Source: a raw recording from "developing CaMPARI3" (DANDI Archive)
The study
CaMPARI is a fluorescent calcium sensor that violet light converts permanently from green to red while calcium is high. Its fluorescence also dims reversibly when it binds calcium, so it can follow activity in real time, with the opposite sign to GCaMP. CaMPARI1 and candidate variants were expressed in mice with viral vectors and compared by two-photon imaging.

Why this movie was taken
It is one of many recordings for comparing variants, and may be uneventful. It shows CaMPARI1 variant 17, delivered by retro-orbital PHP.N virus, in the visual cortex of living mouse phpV17-1 (P60), about 100 µm deep, excited at 950 nm, during visual stimulation (type and timing not stored). Left: fluorescence (active neurons darken). Right: same area, dimming below each pixel's 85th percentile in this clip, in noise units, shown white. The clip runs 0 to 59.6 s, 150 frames 0.4 s apart, each averaging 12 raw frames, smoothed in time and space. It is a crop of a larger field; crop and excerpt were placed using the authors' traces, so not a random sample. Scale not recorded. Motion and bleaching are uncorrected; faint flickering mottle is noise, and movement, bleaching, stray light or vessel shadows can also show.

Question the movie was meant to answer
Does this variant's fluorescence change in the living cortex during visual stimulation, and if so where and when?

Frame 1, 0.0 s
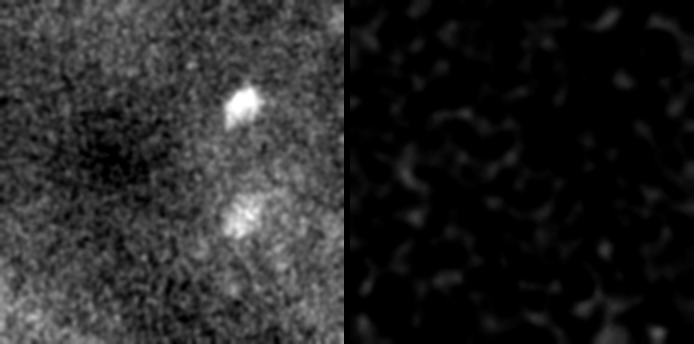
Neurons in the upper visual cortex of a living mouse are carrying CaMPARI1 variant 17, delivered through the blood by a virus that crosses into the brain. At about 100 µm down, these are probably cells near the border of layers 1 and 2/3, surrounded by neuropil, the felt of dendrites and axons through which visual input reaches them. When a neuron fires, calcium enters through voltage-gated channels and binds the sensor's calcium-sensing part, which is thought to push the fluorescent domain into a dimmer state. CaMPARI is known to dim rapidly and reversibly when calcium flows in [PMC6542986], so spiking should darken a cell until calcium is pumped out. The experiment asks whether visual stimulation causes such dimming, separately from permanent violet-driven conversion.

Two compact bright bodies, one brighter than the other, are probably neuronal somata with strong expression. A third, much fainter body is cut off by the edge of the field beyond the brighter neuron, and could be another soma. The haze around them is probably labelled neuropil, and the dark zone beside them may be a vessel's shadow or poorly labelled tissue. In the dimming map neither bright soma stands out from faint, scattered mottle, so both cells sit near their bright level for this clip. That fits low calcium, although one frame cannot show resting activity, and brightness differences between cells may reflect only expression level or focus.

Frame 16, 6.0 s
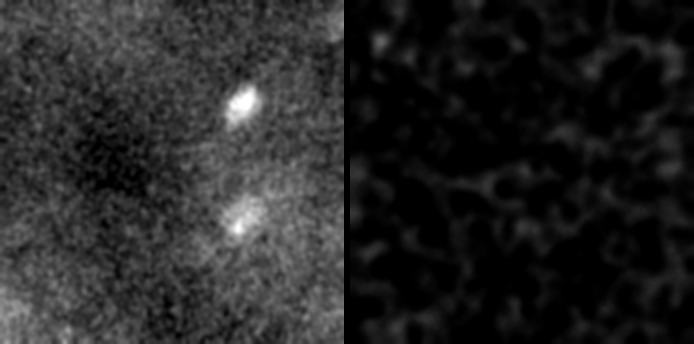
Neither neuron shows a convincing calcium response in these six seconds. Both somata keep their places and most of their brightness, and the dimming map shows no cell-shaped patch over either. The weaker soma looks slightly dimmer and more uneven at 3.2 and 6.0 s but recovers in between, so this is no more than flicker, perhaps from noise or slight brain movement through the focal plane.

The mottle also strengthens across the field at those two times and fades between them. A shared rise in neuropil calcium could do this, but so could movement or fluctuating excitation, and its patchy, shifting pattern does not favour synaptic input.

The cells may simply be quiet: many layer 2/3 neurons are known to fire sparsely and only to preferred stimuli. A few spikes could also leave too little calcium-bound sensor to detect, and without stimulus times silence cannot be told from unresponsiveness.

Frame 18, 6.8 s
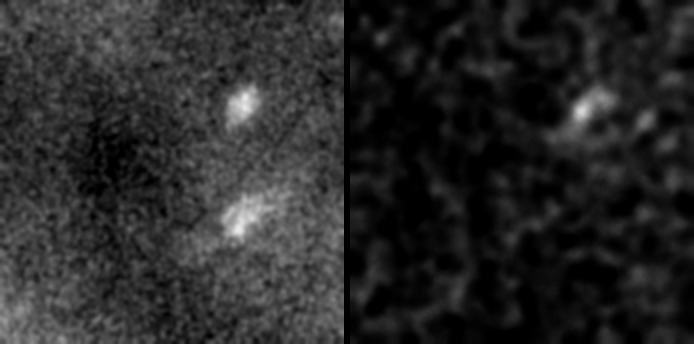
The brighter neuron may be starting its first calcium response. Its soma loses brightness between 6.0 and 6.8 s, by about a quarter of its light above the surrounding neuropil, and dimming that is faint over it at 6.4 s becomes the strongest patch in the map at 6.8 s. If this is activity, a short burst of spikes has probably let calcium in faster than pumps remove it, so more of the sensor is shifting into its dim, calcium-bound form. Time smoothing blurs the true onset.

Movement is a serious rival. The dimming is uneven, peaking toward one edge of the soma and trailing into the neighbouring neuropil, and the whole field darkens slightly. The faint body at the edge of the field also dims, which could be activity in another cell or the same tissue shift. The second neuron looks a little longer but gains no light, so nothing shows that tissue has slipped to expose more of it, and no sideways shift is large enough to explain the loss. A slip in depth remains possible. Dimming that fills the first soma and then fades gradually would favour calcium. Nothing yet ties this to a stimulus.

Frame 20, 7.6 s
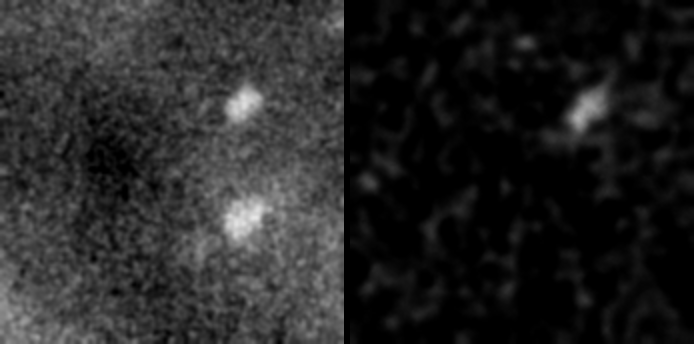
The dimmed neuron is probably holding a real calcium response, now just past its peak. Its dimming is strongest at 7.2 s, when the soma has lost a little under a third of its light above the neuropil, then by 7.6 s weakens while spreading more evenly over the soma. Calcium entering during a burst should dim the sensor throughout the cytoplasm, so a cell-filling patch fits better than the one-edged patch of 6.8 s.

The neighbouring neuron helps separate the explanations. It is as bright as ever by 7.6 s, and the mottle and most of the trailing neuropil signal fade, yet the first neuron stays dim. Movement may therefore have shaped the 6.8 s picture without causing all of the dimming, although a lasting focal shift at this one cell remains possible.

The softening probably marks pumps and exchangers starting to clear calcium, with the sensor's own slow calcium release and the time smoothing prolonging the signal. The second neuron shows no dimming, but the faint body at the field's edge does, and it is recovering too. A second active cell could explain that; so could a small local shift, so the response cannot be called confined to one cell.

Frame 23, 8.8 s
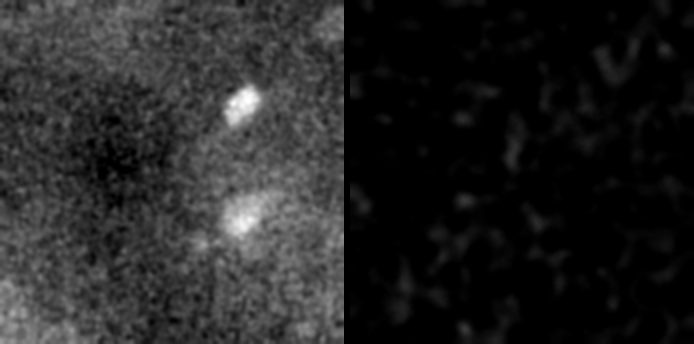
The first neuron has nearly finished its probable calcium response and is back close to its bright, low-calcium state. Its dimming weakens at 8.0 s, is a small remnant at 8.4 s and is gone from the map by 8.8 s, when the soma is bright and compact again, though still somewhat below its level just before the event. Onset took about a second, and from the peak the dimming halved in roughly another, as expected if channels admit calcium quickly during a burst, then pumps and exchangers clear it while the sensor lets go of what it bound. Time smoothing hides the true rates. Recovery of most of the lost light argues against bleaching or permanent conversion, neither of which would reverse this way, though a little bleaching could account for the shortfall.

The second neuron holds steady through the recovery, so a shared gain of light did not restore the first cell. That makes movement and fluctuating excitation weaker rivals to calcium, but does not exclude a shift in depth that affects one cell more than another. One event without stimulus times still cannot be called visually driven.

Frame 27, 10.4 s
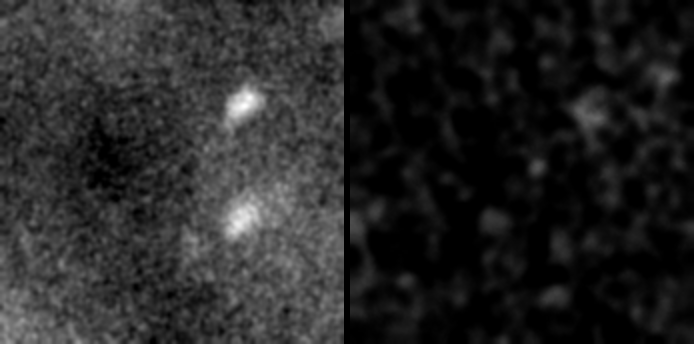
The first neuron may be starting a second, weaker calcium rise, about two seconds after its earlier response cleared. It stays bright through 9.2 s, then dimming appears faintly around its rim at 9.6 to 10.0 s and becomes an uneven patch over the soma by 10.4 s. A few spikes could admit enough calcium to shift some sensor into its dim form, and a rim-first pattern could reflect cytoplasm around a nucleus that holds little sensor.

Movement explains a rim at least as well, because brightness changes most at a cell's edge when tissue shifts. The soma's outline tilts by 10.4 s, the second neuron's stretched glow contracts, and the mottle strengthens across the field, as it did at 3.2 and 6.0 s. The patch is only modestly stronger than that mottle, so this is less convincing than the first event. The second neuron still shows no cell-shaped dimming. Dimming that fills the first soma while the mottle fades would favour calcium.

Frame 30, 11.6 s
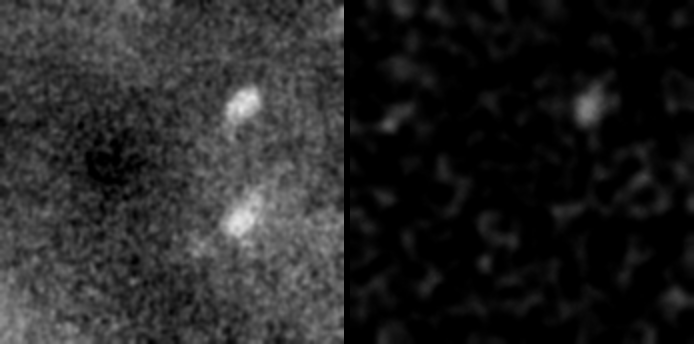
The first neuron has probably fired again, because its doubtful dimming has become a cell-shaped calcium response. The patch strengthens sharply by 10.8 s, at first toward one end of the soma, peaks near 11.2 s as it stretches along the cell's long axis, and is slightly weaker but more even by 11.6 s. The mottle fades over the same period, meeting the test set at 10.4 s, so that event now looks more like calcium than I judged then. Spikes have probably opened calcium channels again, and clearance may just be overtaking entry.

The soma loses a little over a quarter of its light above the neuropil, about as much as in the first event, so much of its sensor probably stays calcium-free or responds weakly. The second neuron slips by about a tenth at 10.8 s together with the field, but is recovering by 11.6 s while the first is still dim. The faint body at the field's edge dims over the same period, so a second cell may be active, or a small tissue shift may contribute.

The two peaks lie about four seconds apart, which could reflect repeated stimuli or spontaneous bursts; two events cannot decide.

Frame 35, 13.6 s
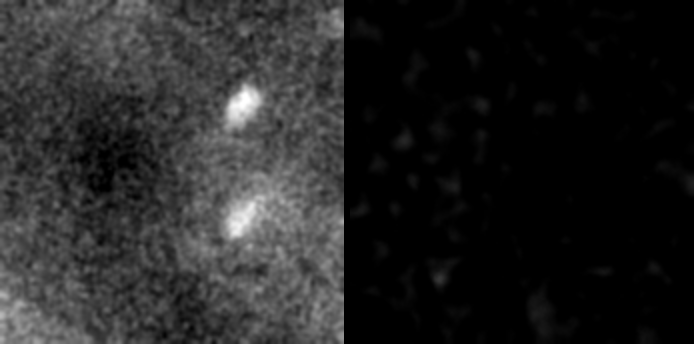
The first neuron has cleared its second probable calcium load and returned to its bright state. Its dimming weakens steadily from 11.6 s, shrinks to a crescent along one side of the soma by 12.8 s, and is essentially gone by 13.6 s, when the soma is bright again. That is over two seconds from the 10.8 s peak, a little longer than after the first event. Pumps, exchangers and slow calcium release from the sensor could account for this, perhaps with a few late spikes, but time smoothing and noise make the difference uncertain. The crescent is one-sided, so a slight shift of the cell's edge explains it better than calcium lingering around the nucleus.

The mottle also fades, most clearly around both neurons, where the neuropil looks slightly brighter. Falling neuropil calcium could do this, but so could a small change in focus or excitation, which may have helped the soma brighten. The second neuron still shows no cell-shaped dimming.

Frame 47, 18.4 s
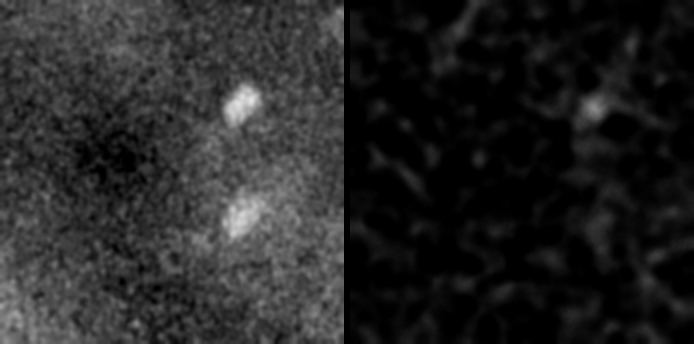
The first neuron may be starting a third calcium rise. Its soma reaches its full low-calcium brightness around 14.4 to 14.8 s, then settles about a tenth lower from 16.0 to 17.6 s, and finally loses brightness faster, so that by 18.4 s a compact patch of dimming lies over it. A new burst admitting calcium could cause the late fall within a second. The earlier step is only a few times the noise and comes with a brief darkening of the field and a slight shift of the tissue, so a few spikes and a small change of focus are both possible. No clear response came near 15 s, so the four-second spacing of the first two events did not continue; a skipped or weak stimulus response or irregular spontaneous firing are all possible.

This time the change is shared. The second neuron also looks duller, with its first faint, soma-sized dimming, and weak dimming runs through the neuropil between them. Common synaptic drive could recruit both cells and their processes, but a focal shift or a dip in excitation would also dim neighbours together, and the mottle strengthens elsewhere too. If the first soma stays dim while the rest recovers, calcium becomes likelier.

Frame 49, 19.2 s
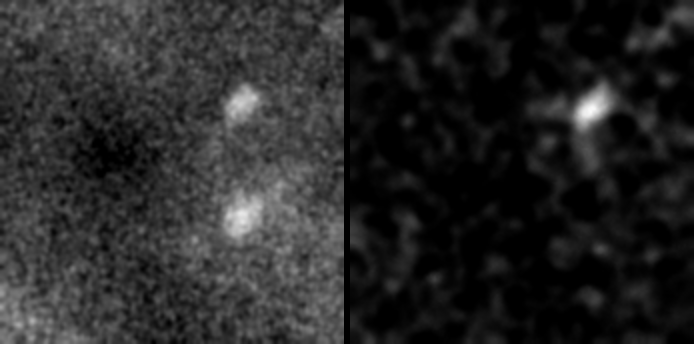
The first neuron is now most likely in a third calcium response, and calcium entry still outpaces clearance. Its dimming strengthens at each step from 18.4 to 19.2 s and spreads from a compact spot to fill the elongated soma, which becomes duller than the second neuron after having been the brighter of the two. A rise lasting about a second suggests several spikes adding calcium faster than pumps remove it, although time smoothing stretches the onset.

The second neuron brightens again and shows no growing cell-shaped dimming, so the sharing I suggested at 18.4 s was, for that cell, probably a brief focal or excitation change. The faint body at the field's edge behaves differently: it has lost nearly half its own light by 18.8 to 19.2 s. It may be another cell recruited by the same input, though a shift in depth could dim both.

Two faint bands of dimming also extend from the soma, one toward the second neuron. They could be proximal dendrites, where back-propagating spikes are known to open calcium channels, but no matching processes are resolved in the fluorescence, so active neuropil or slight movement remains possible.

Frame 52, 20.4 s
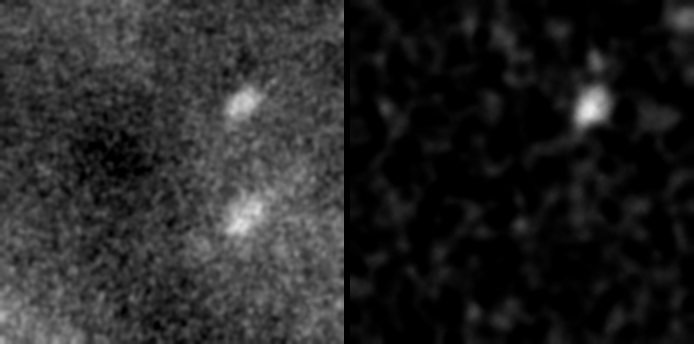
The first neuron is at the crest of its third calcium response, and clearance is probably just beginning to overtake entry. Its dimming strengthens slightly to 19.6 s, holds through 20.0 s at about two fifths of its light above the neuropil, then softens and becomes rounder by 20.4 s while still filling the soma. This plateau outlasts the brief peak of the first event, so the cell probably kept firing for a second or so, with calcium influx roughly balancing pumps and exchangers. Slow calcium release from the sensor and time smoothing could also flatten the crest.

A second body has joined it. The faint one at the field's edge has lost about two thirds of its own light by 20.0 to 20.4 s and shows as a compact patch, far beyond what unlabelled background does, so another cell is probably active at the same time. Its loss peaks later and is proportionally deeper than the first neuron's, which a simple shared loss of light would not produce. A shift in depth affecting both is still possible, but the second neuron stays bright and the mottle weakens slightly.

The two bands I considered as dendrites fade by 20.0 s, and a fainter streak leaves the soma at another angle. Processes should keep their positions, so those bands were more likely mottle or movement.

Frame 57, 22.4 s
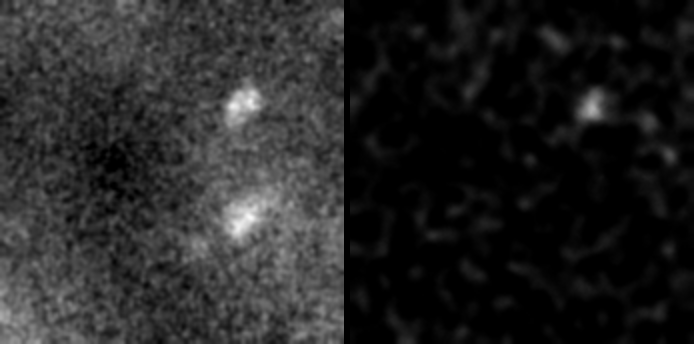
The first neuron is now clearing a calcium load that lasted longer than its earlier ones. My 20.4 s reading that clearance was taking over was premature: dimming rises slightly again and stays strong through 21.6 s, then drops by 22.0 s and leaves a smaller, weaker patch at 22.4 s as the soma brightens. A plateau of over two seconds suggests prolonged firing or a second burst before the first load had cleared, with pumps and exchangers gaining once spikes stopped. Slow calcium release from the sensor may also contribute.

The mottle strengthens around 21.2 s and the second neuron dips with it, so a shared focal or excitation change may explain part of the late rise. The second neuron then recovers, without cell-shaped dimming. The faint body at the field's edge stays deeply dimmed through 21.2 s and regains much of its light by 22.0 s, so it and the first neuron were probably active together, or were moved together in depth.

A short tail of dimming leaves one end of the soma from 21.2 to 22.0 s, then fades with it. It holds its place better than the earlier bands and continues the soma's tapered end, so a proximal dendrite is possible, but the soma's outline also shifts, and movement could produce it.

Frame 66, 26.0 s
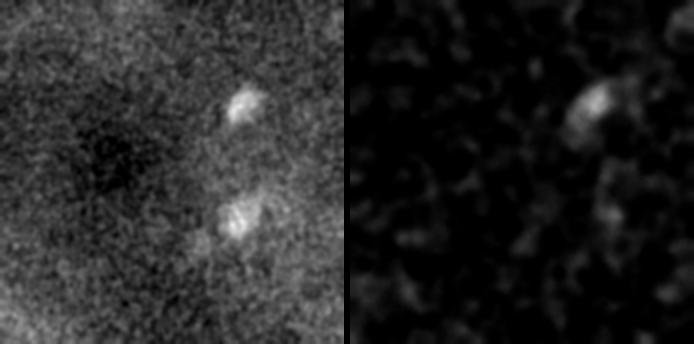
The first neuron clears most of its third calcium load, then may begin a fourth rise before clearance is complete. Its dimming lingers weakly from 23.2 to 24.0 s, and at 24.8 to 25.2 s the soma looks bright again but still lacks about an eighth of its light above the neuropil. This tail is longer than after the brief first event: dimming halved in about two seconds rather than one, as expected if prolonged firing left more calcium for pumps and exchangers to remove, though a few late spikes or the sensor's slow calcium release could also extend it. The faint body at the field's edge dims again between 23 and 25 s while the first neuron does not, so the two are not simply rising and falling with one shift of focus.

Dimming then strengthens over the first soma at 25.6 s and more by 26.0 s as the cell loses brightness. New spikes could do this, but the patch spills past one end of the soma. The second neuron also dulls, with a spot of dimming at its edge rather than over its whole body, and the mottle strengthens. A tissue shift therefore probably contributes. If the patch fills the first soma while its surroundings recover, calcium becomes likelier.

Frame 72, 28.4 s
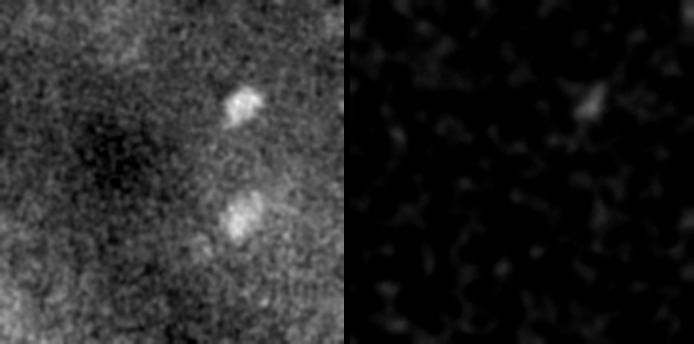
The first neuron has probably had a fourth calcium response and is now clearing it. Its dimming strengthens sharply to 26.4 s, when over a third of its light above the neuropil is lost, stays strong at 26.8 s, then weakens step by step to a faint, narrow patch at 28.4 s as the soma brightens. The spot at the second neuron's edge fades and the spill past the first cell weakens by 26.8 s while that soma's dimming persists. That largely meets the test set at 26.0 s, so tissue shift may have shaped the onset without causing the whole event. The short crest suggests a brief burst, after which pumps and exchangers overtook entry; slow calcium release from the sensor and time smoothing would stretch the decline.

The faint body at the field's edge is at about half its own brightness around 26.0 to 26.4 s, again together with the first neuron, as two co-active cells would be; a shared shift in depth is the rival.

A weak tail leaves one end of the soma from 27.2 to 28.0 s and fades with it. A proximal dendrite could do this, but the patch also narrows and tilts, so residual movement remains plausible.

The four responses are unevenly spaced and differ in length, which could reflect varied stimuli or spontaneous bursts.

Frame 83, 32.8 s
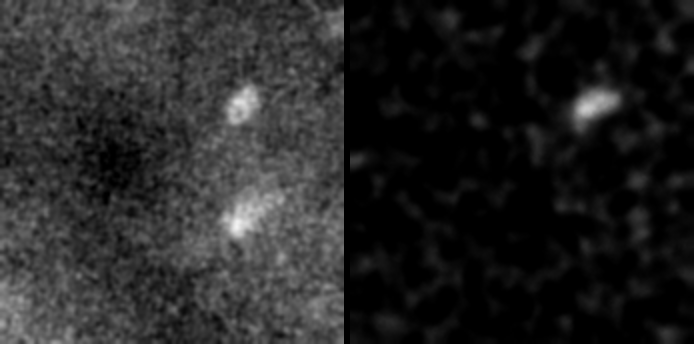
The first neuron has probably begun a fifth calcium response, before fully clearing the fourth. Weak dimming lingers over its soma and rebounds around 30.0 to 30.4 s into a small patch that fills the cell, with about a fifth of its light lost while the second neuron and the body at the field's edge stay near their bright levels. That is above flicker, so a few late spikes probably added calcium; slow release from the sensor alone would not make dimming grow. By 31.2 s the patch has nearly gone from view, although the soma still lacks about an eighth of its light.

Dimming then returns along the soma by 32.0 s and is strong by 32.8 s, as expected if a new burst admits calcium faster than pumps remove it. The soma loses brightness and now shows a darker centre, possibly a nucleus holding little sensor, though noise could mimic that at this size.

Some movement is likely too: the soma looks narrower and more upright, the second neuron's glow stretches to one side, and the mottle strengthens. The second neuron still shows no cell-shaped dimming, so a local response in the first cell remains the better reading. Persistence once the shapes settle would support it.

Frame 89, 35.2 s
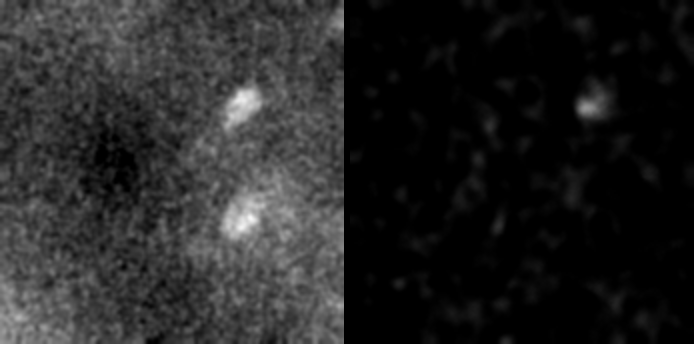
The first neuron has had a fifth calcium response, the deepest so far, and is now clearing it. Its dimming grows to 33.6 s, when nearly half its light above the neuropil is lost, fills the elongated soma and stays strong at 34.0 s, while the cell becomes plainly duller than its neighbour. Spikes probably kept adding calcium for a second or so before pumps and exchangers gained. Dimming then falls at each step, to roughly half its peak by 35.2 s, where an uneven patch remains as the soma brightens.

The mottle is already fading by 34.4 s while the soma is still clearly dimmed, and the second neuron stays bright without cell-shaped dimming. This meets the persistence test and favours calcium over shared light loss. The faint body at the field's edge dims too, but only moderately, whereas it dimmed more deeply than the first neuron around 20 s. Such changing proportions fit separate cells better than one common shift. The remaining patch sits toward one end, so a slight shift may shape it.

A curved streak beside the soma at 33.2 to 33.6 s fades ahead of the soma; a process is possible, but none is resolved. The dark centre I noted at 32.8 s is not evident in the rebrightened soma, so noise now seems likelier than a nucleus.

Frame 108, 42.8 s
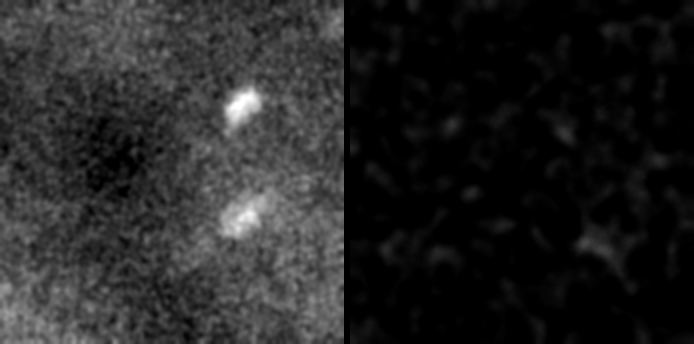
The first neuron clears its fifth calcium load and then stays free of strong responses, in its calmest spell since the first event. Only weak dimming remains over its soma at 36.4 s, and by 38.0 s the cell is back at its full bright level. Pumps and exchangers probably hold calcium low and most of the sensor stays in its bright form. Such recovery after five events argues further against bleaching or permanent conversion as their cause.

The calm is not complete. Around 40.0 s the soma loses about an eighth of its light above the neuropil, as a weak, patchy dimming that runs beyond the cell, and it recovers by 41.2 s; a smaller loss is starting at 42.8 s. Both come just after the mottle strengthens, so field-wide flicker or slight movement can take a little light from this soma. A few spikes could do the same. These dips are less than half as deep as the weakest of the five responses, and the second neuron barely changes.

The last three strong onsets came roughly seven seconds apart, but only this weak dip is seen near 39 to 40 s; a non-preferred stimulus, a pause or irregular spontaneous firing could explain that. The body at the field's edge is moderately dim from 40 to 42 s, outlasting the first neuron's dip. A faint patch beside the second neuron at 42.8 s misses most of its soma and is probably mottle or an edge shift.

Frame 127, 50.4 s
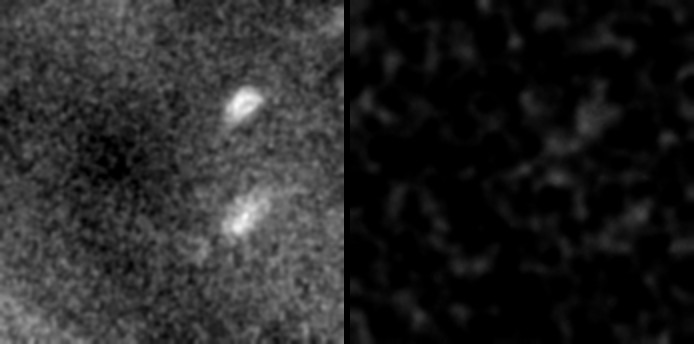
The first neuron goes on for some 14 s without a strong response, but shows repeated weak hints of calcium entry. It loses about a seventh of its light at 43.6 s and is fully bright again from 44.8 to 46.4 s. A faint soma-sized patch forms by 47.6 to 48.4 s, has nearly gone by 49.2 s and returns at 50.4 s. Each of these takes 14 to 16 per cent of the soma's light, about half the loss in the weaker of the five earlier responses but more than comparable background shows. One or a few spikes could bind a little of the sensor this way. At 48.0 to 48.4 s the mottle has already faded while the cell stays dim, which favours calcium.

The tissue also shifts slightly just before 48 s, by too little sideways to explain the loss, though a change in depth could. At 50.4 s the mottle strengthens across the field, and the dimming trails from the soma into neuropil. Slight movement, falling excitation or shared neuropil input could each contribute. The second neuron shows patches beside it but no cell-shaped dimming.

The loss of strong responses after five in under 30 s suggests a change in stimulus, brain state or firing pattern, but the missing stimulus times prevent a choice. If dimming grows to fill the soma, a sixth strong response becomes likely.

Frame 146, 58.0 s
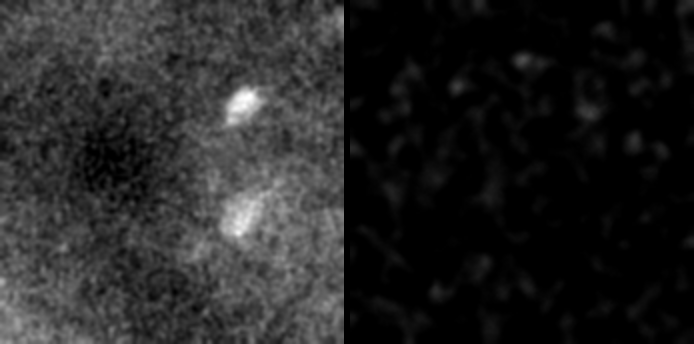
The first neuron does not develop a strong sixth response, so it has now gone over 20 s without one. The weak dimming of 50.4 s lies over the soma at 50.8 s but never deepens: by 51.6 s a narrow streak crosses part of the cell, and from 54.4 to 56.0 s the soma is fully bright. A few spikes could have left so small a trace, but mottle or a slight shift is also possible. Calcium probably stays low because little firing challenges the pumps and exchangers.

A similar weak dip follows. As the mottle strengthens at 56.8 s the soma begins to dim, by 57.2 to 57.6 s a faint patch covers it and about a seventh of its light is lost, and at 58.0 s a faint ring with a spot at one end is what remains. The second neuron loses nothing at the dip's peak, which fits a little calcium in one cell; a small tissue shift at about 57 s is the rival.

Across the clip, the first of two bright neurons gave five probable, strong, reversible responses, all before about 36 s, then only weak dips, with its brightness preserved near the end. A faint body at the field's edge often dimmed with it. Variant 17 therefore probably reports activity here, but a visual cause remains untested.

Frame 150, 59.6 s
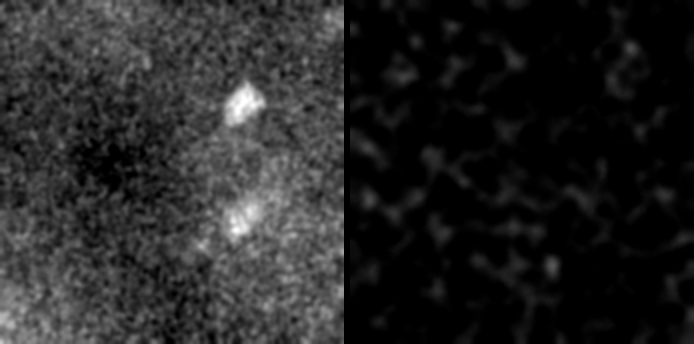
The first neuron ends the clip in its bright, low-calcium state, with no strong sixth response. The faint ring around its soma at 58.0 s fades by 58.8 s and the cell is within a few per cent of full brightness to 59.6 s. The ring was the end of a weak dip that had covered the soma and then faded over about a second, much as the larger responses did, so a few spikes admitting a little calcium are as plausible as a brief shift. Any firing was probably too sparse to leave much sensor calcium-bound.

The second neuron looks smaller and patchier by 59.6 s, but dimming only crosses its edge as part of a strengthening field-wide mottle. The image also turns grainier, probably because time smoothing has fewer frames to average at the clip's end, so neither change is good evidence of calcium entry or neuropil activity.

The evidence still favours variant 17 reporting reversible activity in one bright neuron, strongly five times before about 36 s and at most weakly since. The second cell's silence could mean little firing, different stimulus preference or weak sensor response, and without stimulus times, visual drive remains unproven.

